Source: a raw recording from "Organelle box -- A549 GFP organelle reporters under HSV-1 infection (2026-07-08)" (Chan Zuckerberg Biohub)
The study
Live A549 human lung adenocarcinoma cells, each well carrying one GFP-tagged organelle marker, are left uninfected or infected with mCherry-tagged herpes simplex virus 1 (HSV-1) at MOI 3 and imaged on a spinning-disk confocal every 3 h.

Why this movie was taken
It is one field of an uninfected control (well A5), among 14 control and 21 infected fields with this marker; nobody chose it for what it shows, and it may be uneventful. Top left: GFP-tagged ATP1B3, a plasma membrane marker. Top right: label-free phase reconstructed from brightfield. Bottom left: the virus's mCherry channel. Bottom right: Hoechst (DNA). GFP is a maximum projection that may not span the cells' whole depth; the other panels are one plane. There are only 7 frames, at 0, 3, 6, 9, 12, 15 and 18 h after virus was added to the infected wells; no virus was added here. Cells can move, divide or detach unseen between frames. Scale 0.351 µm per pixel. Contrast is fixed, with gamma 0.7 for fluorescence; the brightest parts can saturate. Bleaching, drift and focus are uncorrected. Fields of one well may overlap and are not independent replicates.

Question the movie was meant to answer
Without virus, what do the ATP1B3 signal, the cells and their nuclei look like over 18 h, as a comparison for infected wells?

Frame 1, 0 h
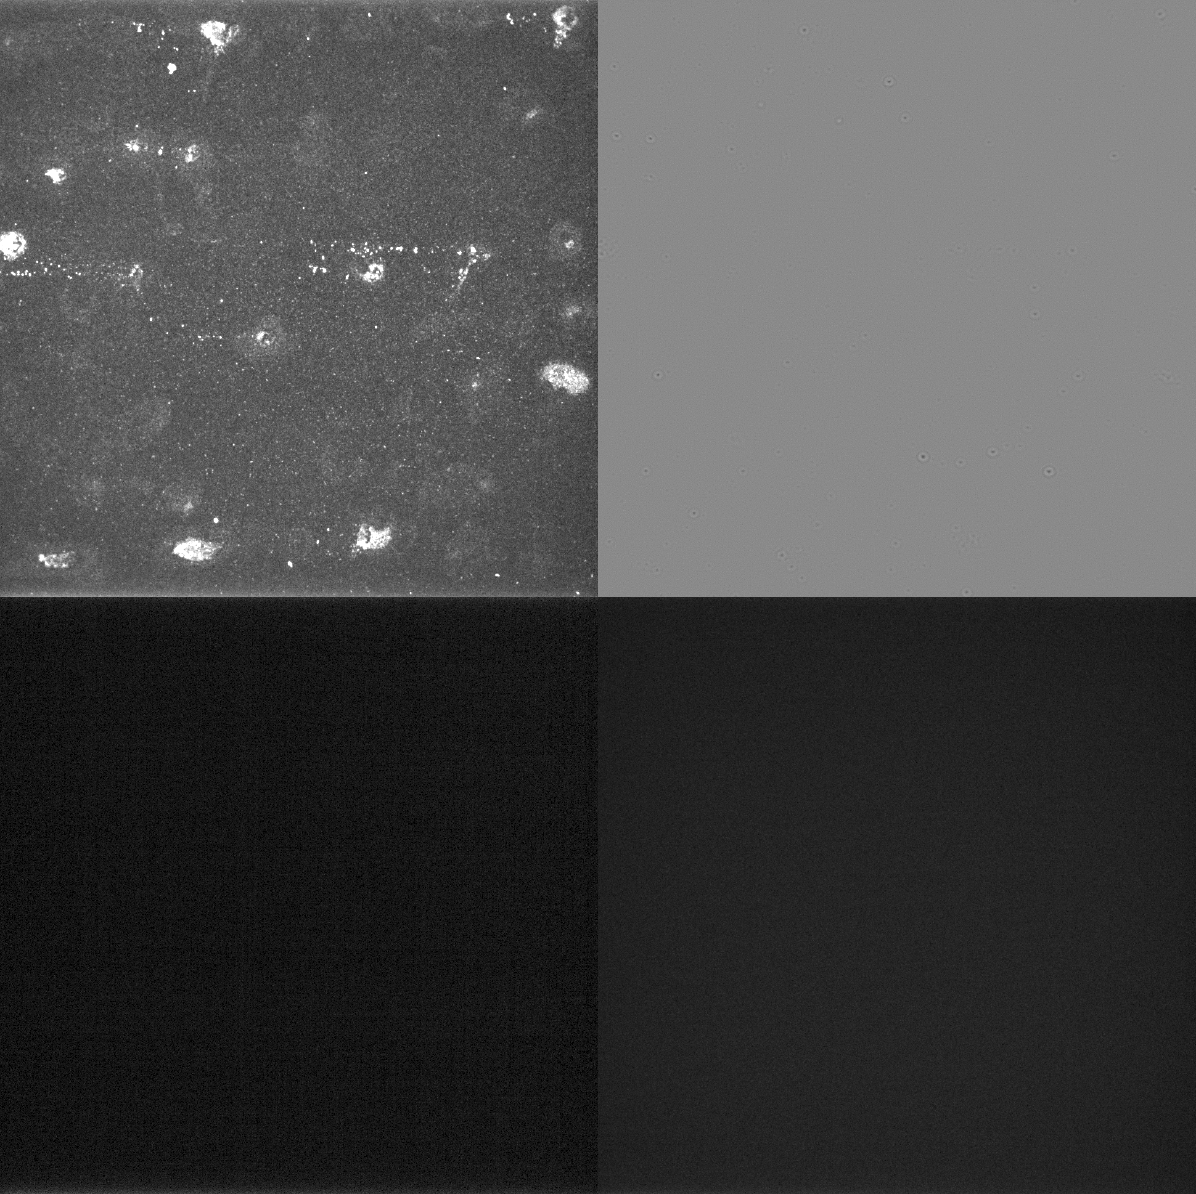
A549 cells are lung epithelial cells that normally spread on the substrate and form contacts with their neighbours. ATP1B3 is the β3 subunit of the Na⁺/K⁺-ATPase: it helps the catalytic α subunit fold and reach the plasma membrane, where the pump exports three Na⁺ and imports two K⁺ per ATP. Tagged ATP1B3 should therefore outline healthy cells. HSV-1 remodels membranes and nuclei in other work, and this uninfected well is meant to give the baseline.

Here the cells do not show that baseline, although another field of this well has spread, touching cells with bright nuclei at the same time. ATP1B3 marks only scattered, compact patches, the larger ones about 10–18 µm long, and some faint round halos about 14–20 µm across. Several patches adjoin straight rows of ATP1B3-positive puncta, up to about 60 µm long and mostly along one shared axis. These are probably membrane left on the substrate as cells were dragged or crawled away. The common direction suggests fluid shear, but broken retraction fibres are also known to leave bead-like strings behind migrating cells [PMC11473597], so the cause is open.

Phase shows faint granular texture on the largest patches but no spread cell bodies, and Hoechst resolves no nuclei. Probably few cells remain attached, since the puncta are sharp and cells spread beside them should show. But the ATP1B3 and Hoechst backgrounds lie far above those of cell-free gaps in the other field, so a focal offset cannot be excluded. The virus channel has no distinct signal, as expected without virus.

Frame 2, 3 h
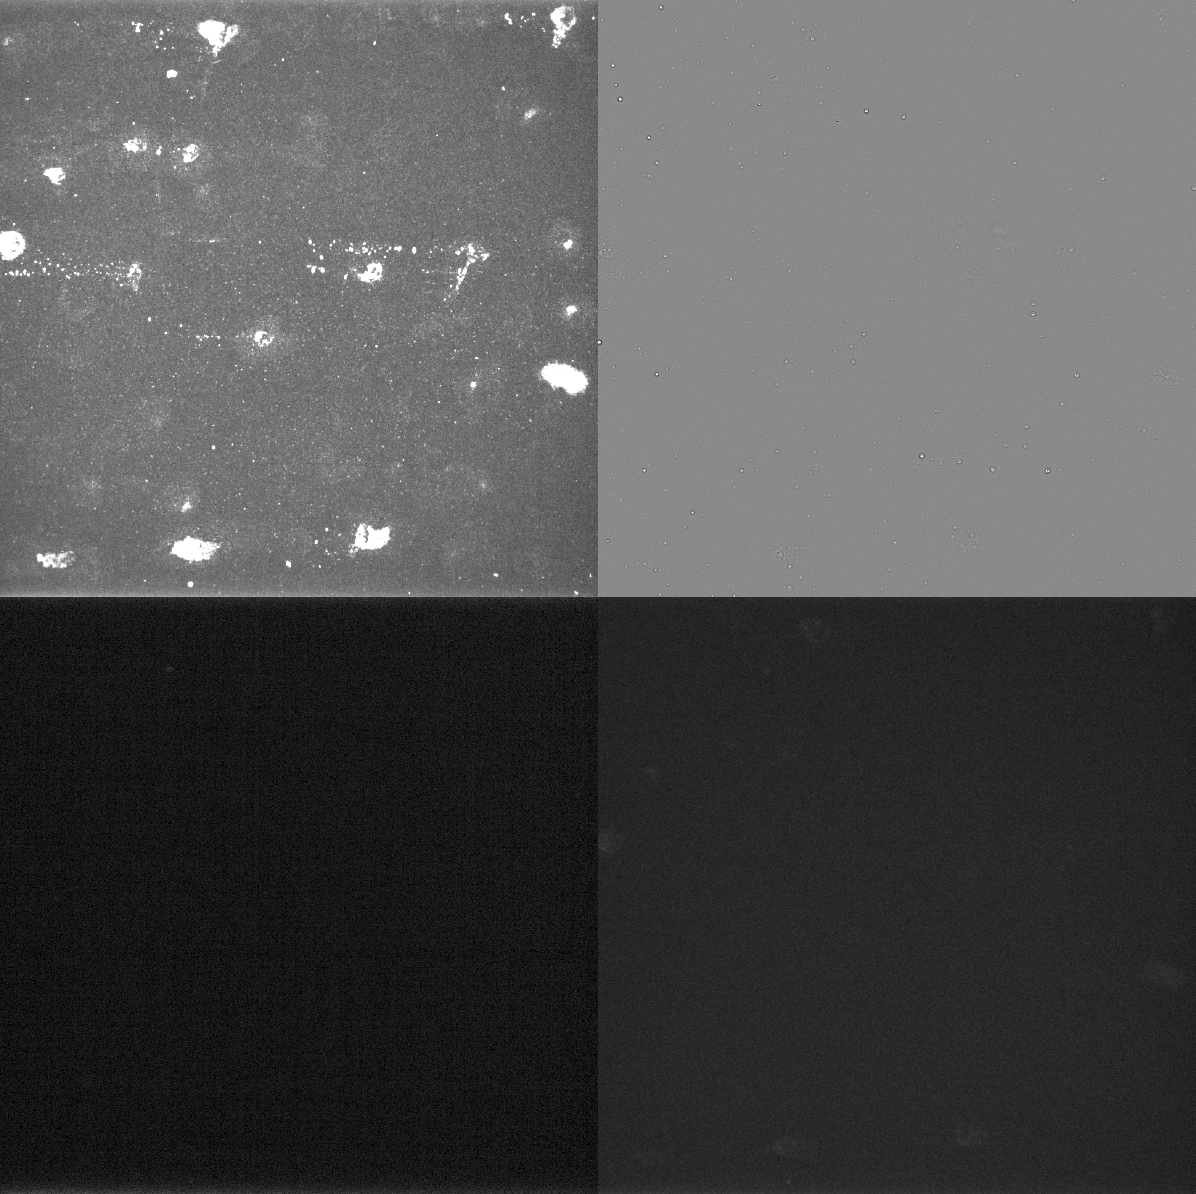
The ATP1B3-positive patches and puncta rows stay in place over 3 h, keeping nearly the same outlines and spacing. Living A549 cells would usually ruffle, shift or change shape in that time, as they visibly do in another field of this well, so these look more like inert membrane stuck to the substrate than active cells. No row lengthens, which favours trails left before imaging over fibres forming behind migrating cells.

The patches that are not saturated and the background both brighten by roughly 1.4-fold, and phase now shows many more small particles crisply. A shared rise like this fits a focal change better than new ATP1B3 synthesis or delivery. Phase still resolves no spread cell bodies, strengthening the case that few cells remain attached here.

Hoechst now gives faint smudges over most of the larger patches, and weak signal along the puncta rows too. Structures as small as the puncta cannot be nuclei, so much of this signal is probably membrane- or debris-bound dye, autofluorescence or bleed-through, though the patches could hold residual DNA. An mCherry-channel speck coincides with a particle about 3 µm across that is ATP1B3-channel bright and also shows in Hoechst. It has moved about 2 µm relative to the fixed patches since 0 h, so it is a loose, probably autofluorescent fragment and not virus.

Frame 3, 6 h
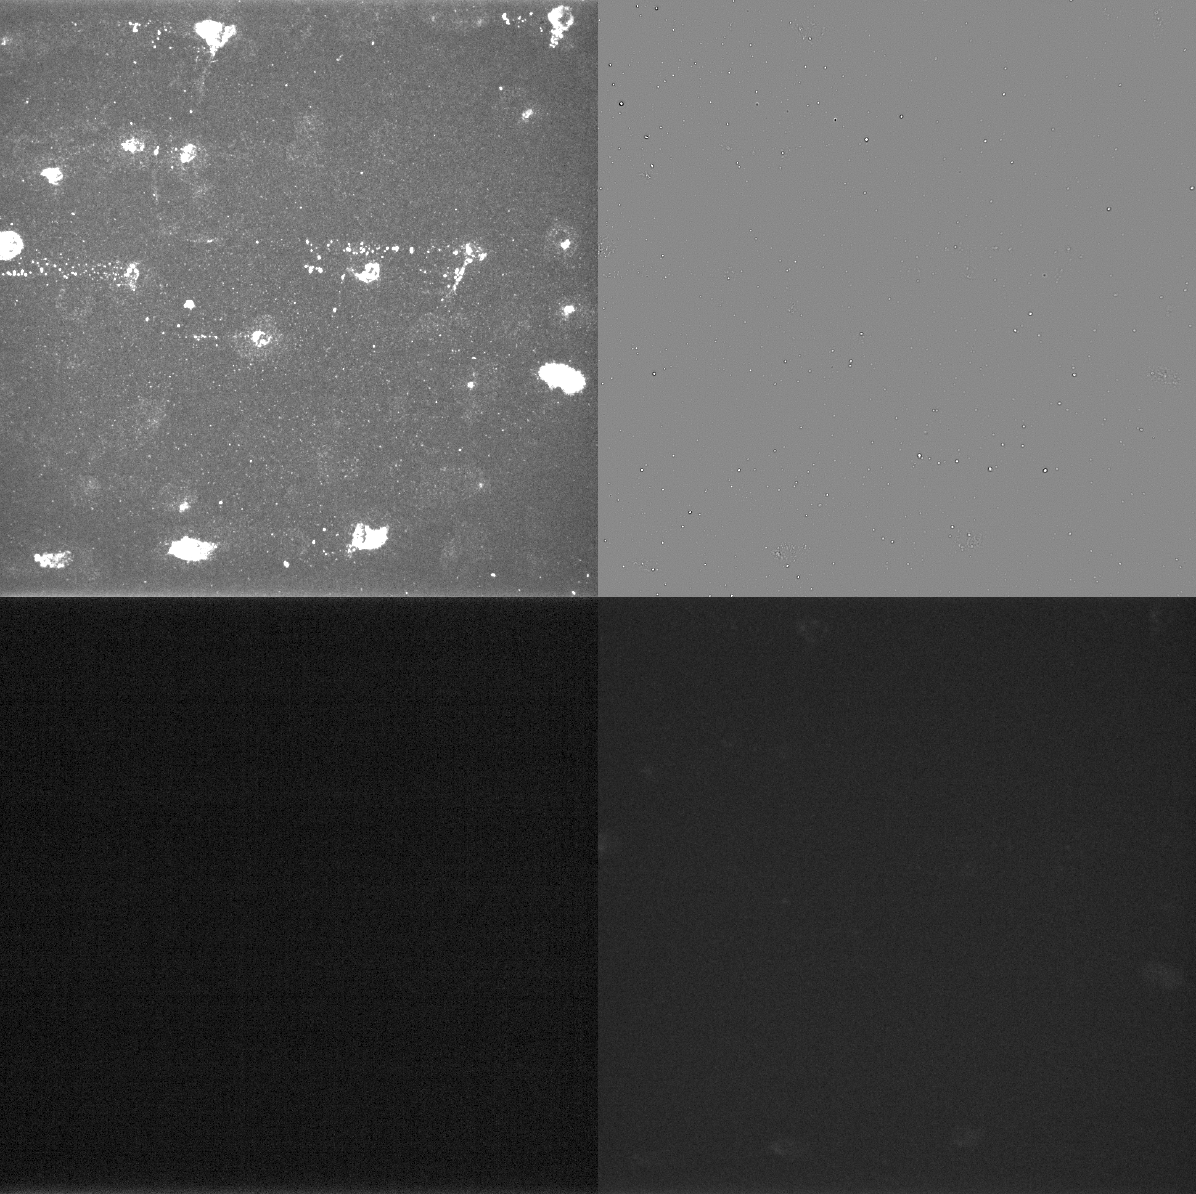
The ATP1B3-positive patches and rows of puncta again keep their shapes and relative spacing, and all shift together by less than a micron, which is stage drift, not migration. Six hours without ruffling, spreading or rearrangement strengthens the reading that these are inert membrane remnants stuck to the substrate. A living A549 cell would normally recycle and reshape its plasma membrane over this time.

What changes is a few loose particles. The compact particle that carried the mCherry-channel speck has gone, and the speck with it, which fits a mobile, autofluorescent fragment and not virus. Another small particle near the lower substrate has also gone, while one of similar size has appeared in open space between the puncta rows. These are probably debris detaching and settling, though 3 h gaps cannot show whether any is the same particle moved.

Hoechst still shows only faint smudges over the larger patches, and phase resolves no cell bodies, so there is still no sign of cells recolonising this field.

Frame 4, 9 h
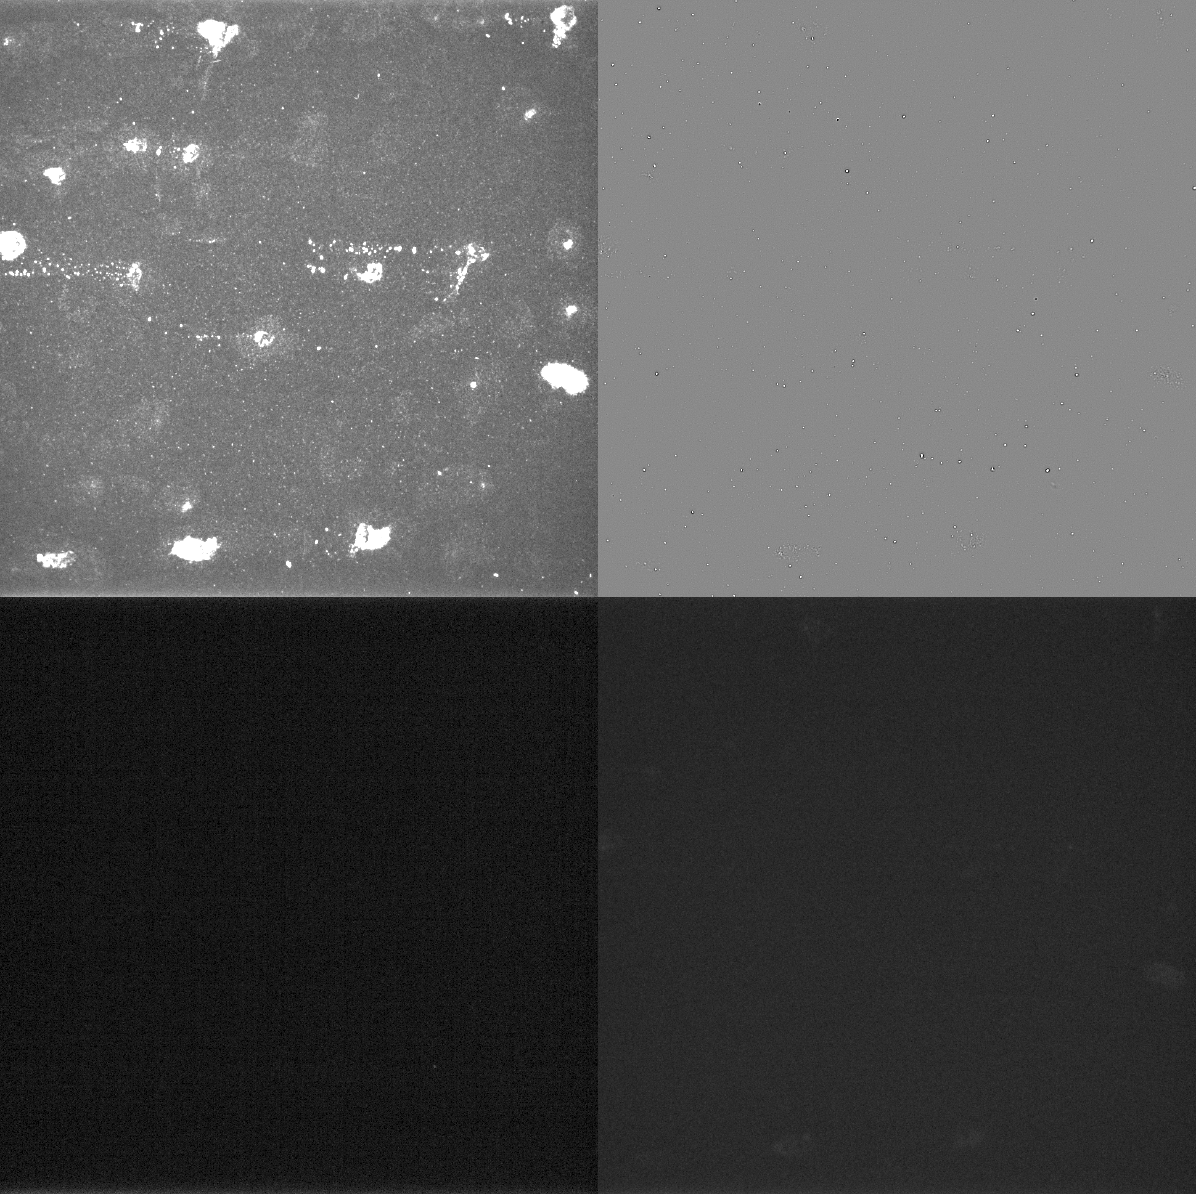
The ATP1B3-positive patches and puncta rows still behave as inert membrane left on the substrate. After 9 h they keep the same outlines and spacing, and all shift together by roughly a micron, as stage drift would produce. No patch spreads, rounds up or extends a new row.

Only loose material turns over. The compact particle that had appeared between the puncta rows by 6 h is gone, so it never attached firmly, while small ATP1B3-channel particles have appeared elsewhere. One of these lies within a micron or two of a new mCherry-channel speck, again suggesting autofluorescent debris rather than virus.

Faint round halos, some centred on patches, are slightly clearer and stay in place. They could be thin membrane footprints of detached cells, or out-of-focus rounded cells above. Their fixed positions favour footprints, but neither phase nor Hoechst can settle it. Hoechst smudges remain weak, with no nuclei resolved, so this field remains a poor baseline for healthy A549 cells.

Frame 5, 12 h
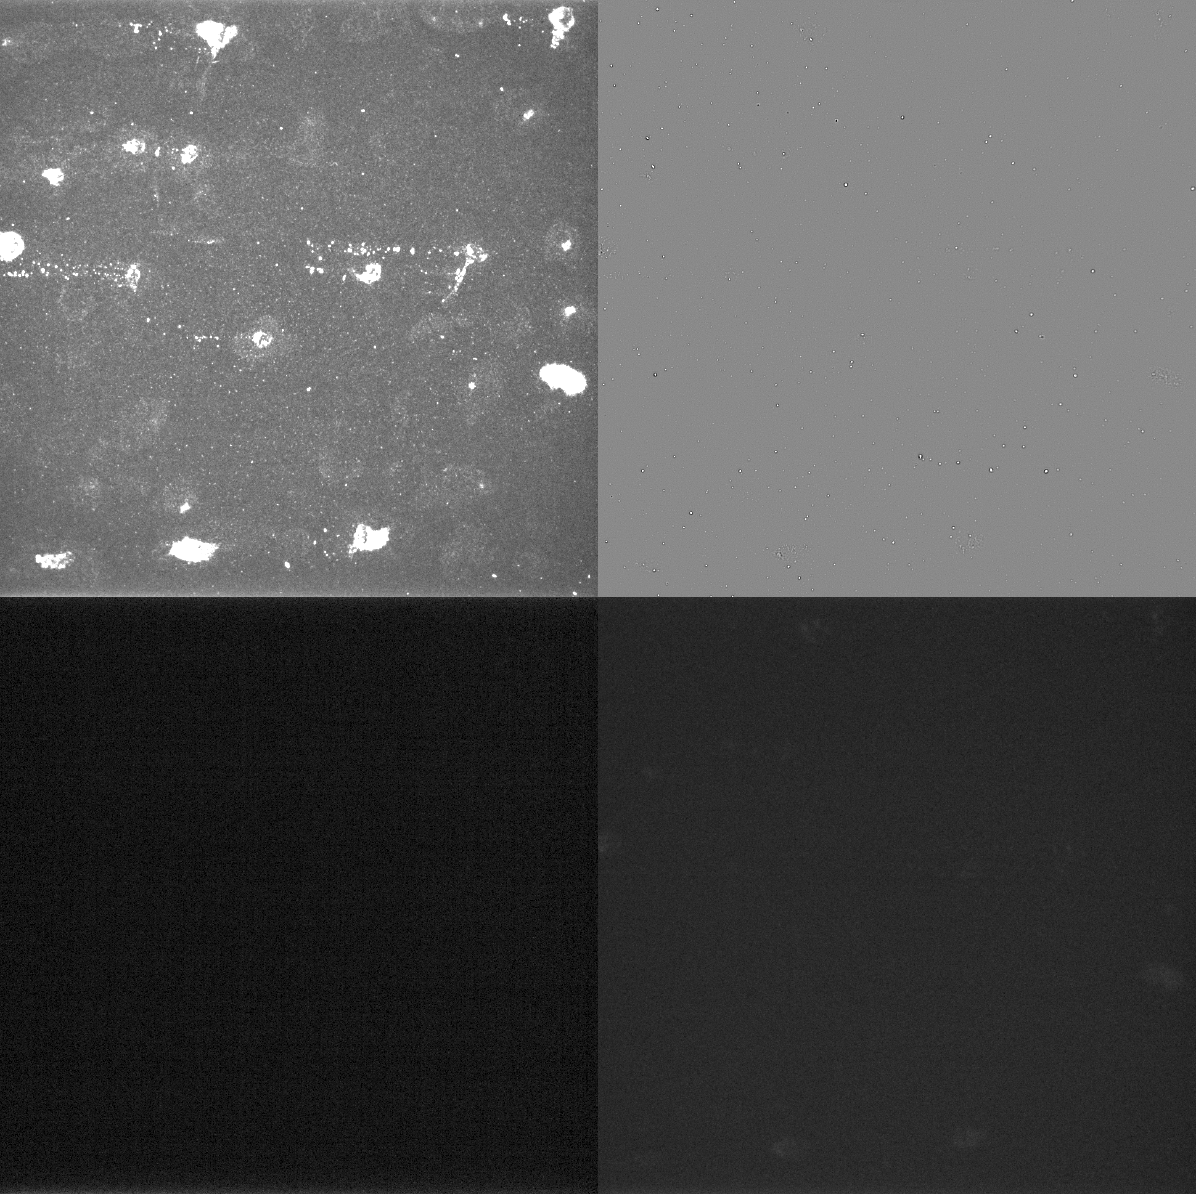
The attached ATP1B3-positive membrane stays inert for another 3 h. Patches and puncta rows keep their outlines and spacing apart from a shared shift of less than a micron, which is stage drift. None spreads, retracts or breaks up, so the material is stuck firmly and neither being remodelled by living cells nor visibly degraded.

Loose debris still turns over. The mCherry-channel speck and the ATP1B3-channel particle beside it are both gone, again fitting a mobile autofluorescent fragment and not virus.

Hoechst smudges over the two large patches near the lower edge stay far too dim to call nuclei and do not become more compact; their small changes in brightness and extent lie within the variation already seen, so there is no sign of condensing DNA. The granular phase texture on the largest patches also persists, so they contain some residual cell material, though phase still shows no spread cells. The stationary halos remain either footprints or out-of-focus cells.

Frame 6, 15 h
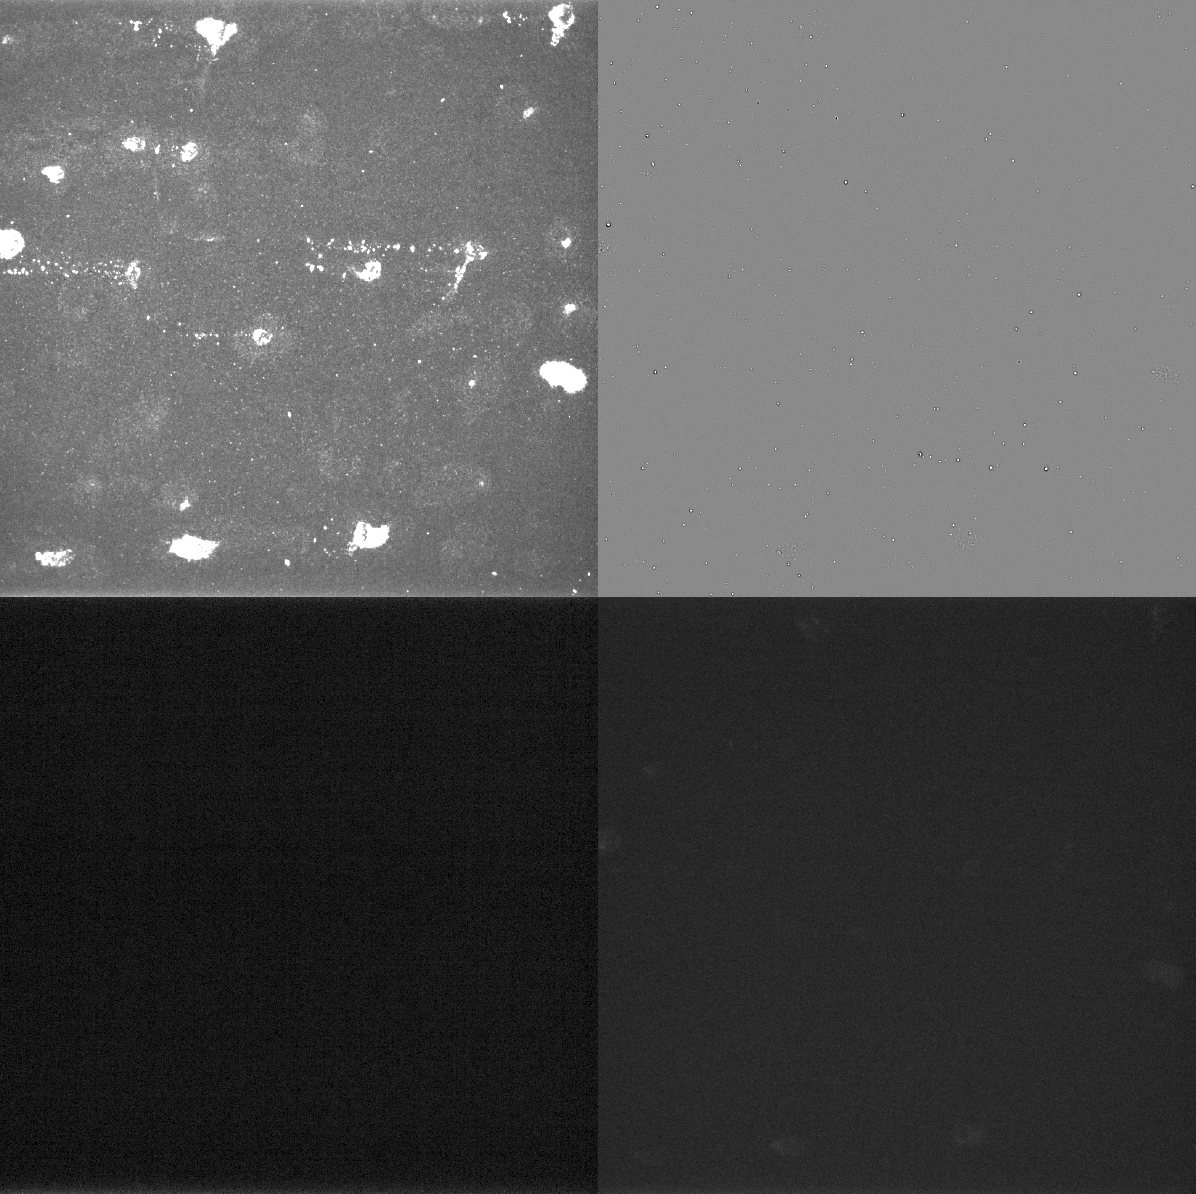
The ATP1B3-positive membrane remains stuck and inert: over another 3 h the patches and puncta rows keep their outlines and spacing, and all shift together by less than a micron, as stage drift would. Persistent fluorescence does not imply living cells, because GFP is known to be a very stable protein, with a half-life of about 26 h for the wild type [PMC6359690], and can outlast the cell that made it. The largest patches are saturated, so a slow loss of ATP1B3 from them could go unseen.

Only loose debris changes. One small ATP1B3-channel particle in the open space below the puncta rows has gone and another lies about 10 µm away, possibly the same particle moved, and phase also shows particles lost and gained. The mCherry channel shows no distinct speck.

The Hoechst smudges near the lower edge are essentially unchanged, with no trend toward condensing or dispersing DNA. Phase keeps its granular texture over the largest patches, but shows no spread cells arriving. The halos also stay in place, still unexplained.

